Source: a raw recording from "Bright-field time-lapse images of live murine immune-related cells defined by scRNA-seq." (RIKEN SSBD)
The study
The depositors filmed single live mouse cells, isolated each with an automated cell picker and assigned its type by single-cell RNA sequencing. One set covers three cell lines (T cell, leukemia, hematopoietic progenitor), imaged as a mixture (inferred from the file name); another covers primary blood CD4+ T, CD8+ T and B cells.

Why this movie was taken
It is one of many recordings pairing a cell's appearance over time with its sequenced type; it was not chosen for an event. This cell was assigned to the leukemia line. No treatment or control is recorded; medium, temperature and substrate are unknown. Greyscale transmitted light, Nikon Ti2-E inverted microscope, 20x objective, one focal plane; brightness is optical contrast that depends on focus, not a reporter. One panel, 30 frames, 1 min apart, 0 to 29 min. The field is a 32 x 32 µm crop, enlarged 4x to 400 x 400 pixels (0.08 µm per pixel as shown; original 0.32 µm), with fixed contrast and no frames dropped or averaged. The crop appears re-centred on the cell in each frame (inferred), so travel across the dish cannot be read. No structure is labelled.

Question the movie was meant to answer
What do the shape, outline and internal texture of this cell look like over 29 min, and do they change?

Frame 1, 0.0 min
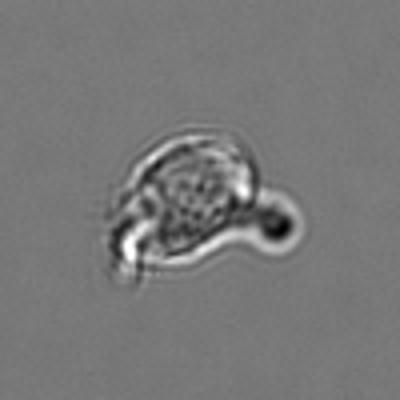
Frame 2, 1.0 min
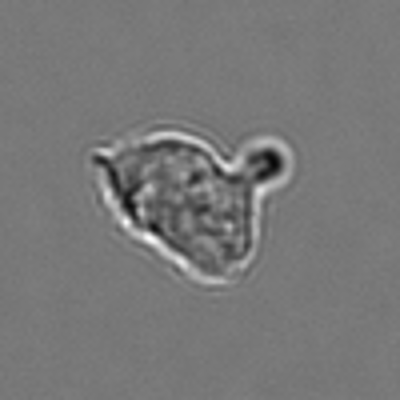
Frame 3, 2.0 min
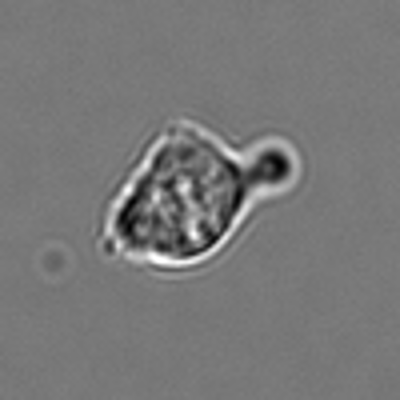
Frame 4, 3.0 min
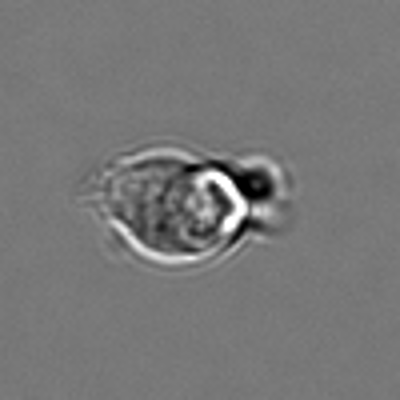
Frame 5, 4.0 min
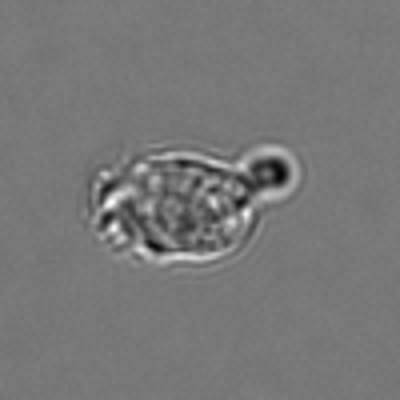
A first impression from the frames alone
A stalked, granule-poor knob stays attached through every change of shape. In all 30 frames the knob sits on one neck. It is nearly round in most frames, optically dense, and lacks the coarse granules of the body. It keeps a similar size while the body goes from disc to wedge to bent oval. It usually shows the simple dark-centre, bright-halo look of an out-of-focus sphere, so it may be lifted off the dish (inference). Leukocyte uropods can be raised (established knowledge), but such a constant ball on a thin stalk could also be a persistent cytoplasmic compartment, a midbody remnant or a retained fragment. The notes argue uropod versus fragment; its constancy, separate content and probable height are not explained.

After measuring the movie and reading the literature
The stalked knob is the cell's crawling tail
A small ball on a neck that stays on this one mouse leukemia cell for half an hour points backward at the end of 26 of 28 measured crawling steps, so it is most likely the ordinary tail (uropod) of a crawling white blood cell, although no molecular marker was available to prove it.

No molecular, membrane or z-stack test can be run on these data, so the identity of the knob is inferred from shape and behaviour.

White blood cells that crawl have a ruffling front and a narrow tail, the uropod. Is the ball on a stalk carried by this mouse leukemia cell that tail?

The ball is real: one knob on one neck in 30 of 30 frames. It is 2.6 ± 0.2 µm across its dark part and 3.5 ± 0.2 µm at its halo, while the body changes from disc to wedge to bent oval. The stalk is less constant than described, and the ball is lobed in a few frames.

'Trailing' could be tested, because background mottle registers from frame to frame and passes closure and unrelated-pair checks. The cell crawled about 165 µm, turning through more than 180 degrees. The ball pointed backward at the end of 26 of 28 moving steps, and at the start of 25 of 28. A circular time shift destroys the alignment. The exceptions were at slow or turning steps such as 5, 26 and 27. Trailing does not by itself separate a tail from a towed object.

'Granule-poor' is not established. My contrast measure could not decide. In sister cell plate11_57 the knob looks textured by eye in the 5 of 26 viewed frames where it is near focus, though darkness and texture did not correlate overall (0.09). Focus is a sufficient reason for the smooth look; height remains unmeasured.

A lasting knob appears in 2 of 3 other leukemia cells; the third has only changeable knobs. One T-line and one progenitor cell lack it. In plate11_57 it trails in 14 of 14 steps that could be registered, of 29, with hand-placed positions. Six cells cannot show that the knob is specific to this line.

Could processing produce it? There is no projection or averaging. Fourfold enlargement and a single focal plane can hide granules and smooth the ball, but cannot make a stalked ball that swings around the cell. Re-centring could shift the crop when the knob swings, by roughly 0.4 µm from the knob's share of the area (inference), against steps of about 5 µm; the body track, which removes this, gives the same result.

The nearest paper opened describes T-cell uropods 3-5 µm long and about 3 µm across (PMC2276041); crawling leukemia cells with pronounced uropods are also in print (PMC9763939). Position, size, neck, persistence and recurrence fit a uropod, at about 90%. What is untested is contents, continuity and cause. Nothing new in biology is left; this is most likely an ordinary leukocyte tail.

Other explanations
1. Retained fragment or adherent debris towed along (about 4%). For: would trail passively; trailing does not exclude it. Against: similar organ on 2 of 3 other leukemia cells, smooth neck of changing width, no detachment in 30 frames. Deciding test (bleaching or membrane dye) cannot be run. 
2. Midbody remnant (about 2%). For: round, persistent. Against: remnants are usually about 1-2 µm (established knowledge, not looked up), this is 2.6-3.5 µm with a neck that broadens; 2 other cells carry a similar, in one case larger, knob. Marker test cannot be run. 
3. Specialised compartment distinct from a uropod (about 3%). Its supports were constancy, which a uropod also gives, and lack of granules, which is not established. 
4. Bleb or apoptotic body (about 1%). Against: size CV 6-7% over 29 min and a cell that keeps crawling. The transient knobs of plate12_45 may be blebs. 
5. Processing artefact: see full report; not a source of the knob, but a likely source of its smooth look.

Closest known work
Nearest: PMC2276041 (passages opened): T-cell uropod is a trailing cytoplasmic projection 3-5 µm long and about 3 µm across. Same position and size; differs in cell type and mostly 3-D matrix. 
PMC9763939 (passages opened): human B-leukemia line MEC-1 is highly polarised with pronounced uropods and crawls under confinement. Same organ in a leukemia line; differs in species and confinement. 
PMC7010256 (passages opened): 10-38% of human CLL cells polarise spontaneously; polarised cells have a uropod. 
PMC9090490 (passages opened): smooth, landmark-like rear uropod against dynamic front in T cells, 3-D. 
PMC2808253 and PMC3619129, passages opened: uropod mechanism in T cells. 
Midbody-remnant papers PMC7994562, PMC7525647: openings only, not opened. 
Left as new: only that unlabelled cells of this deposited mouse leukemia line show it; no new biology.

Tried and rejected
Fine-scale contrast as a granule test: dominated by the dark centre, cannot decide. Darkness against texture in plate11_57: correlation 0.09, so it did not support the focus explanation numerically; that rests on viewing the in-focus frames. High-gain views saturated. Registration in plate13_19 too weak. Lag of the knob behind motion: best match one frame after step start, but 1-min steps would give this anyway, and shared body-position error favours step end; not claimed. First script failed on an import. Main-movie knob positions were hand-seeded then refined; those of plate11_57 were hand-placed only, and its test used knob steps, which enter both sides of the comparison.

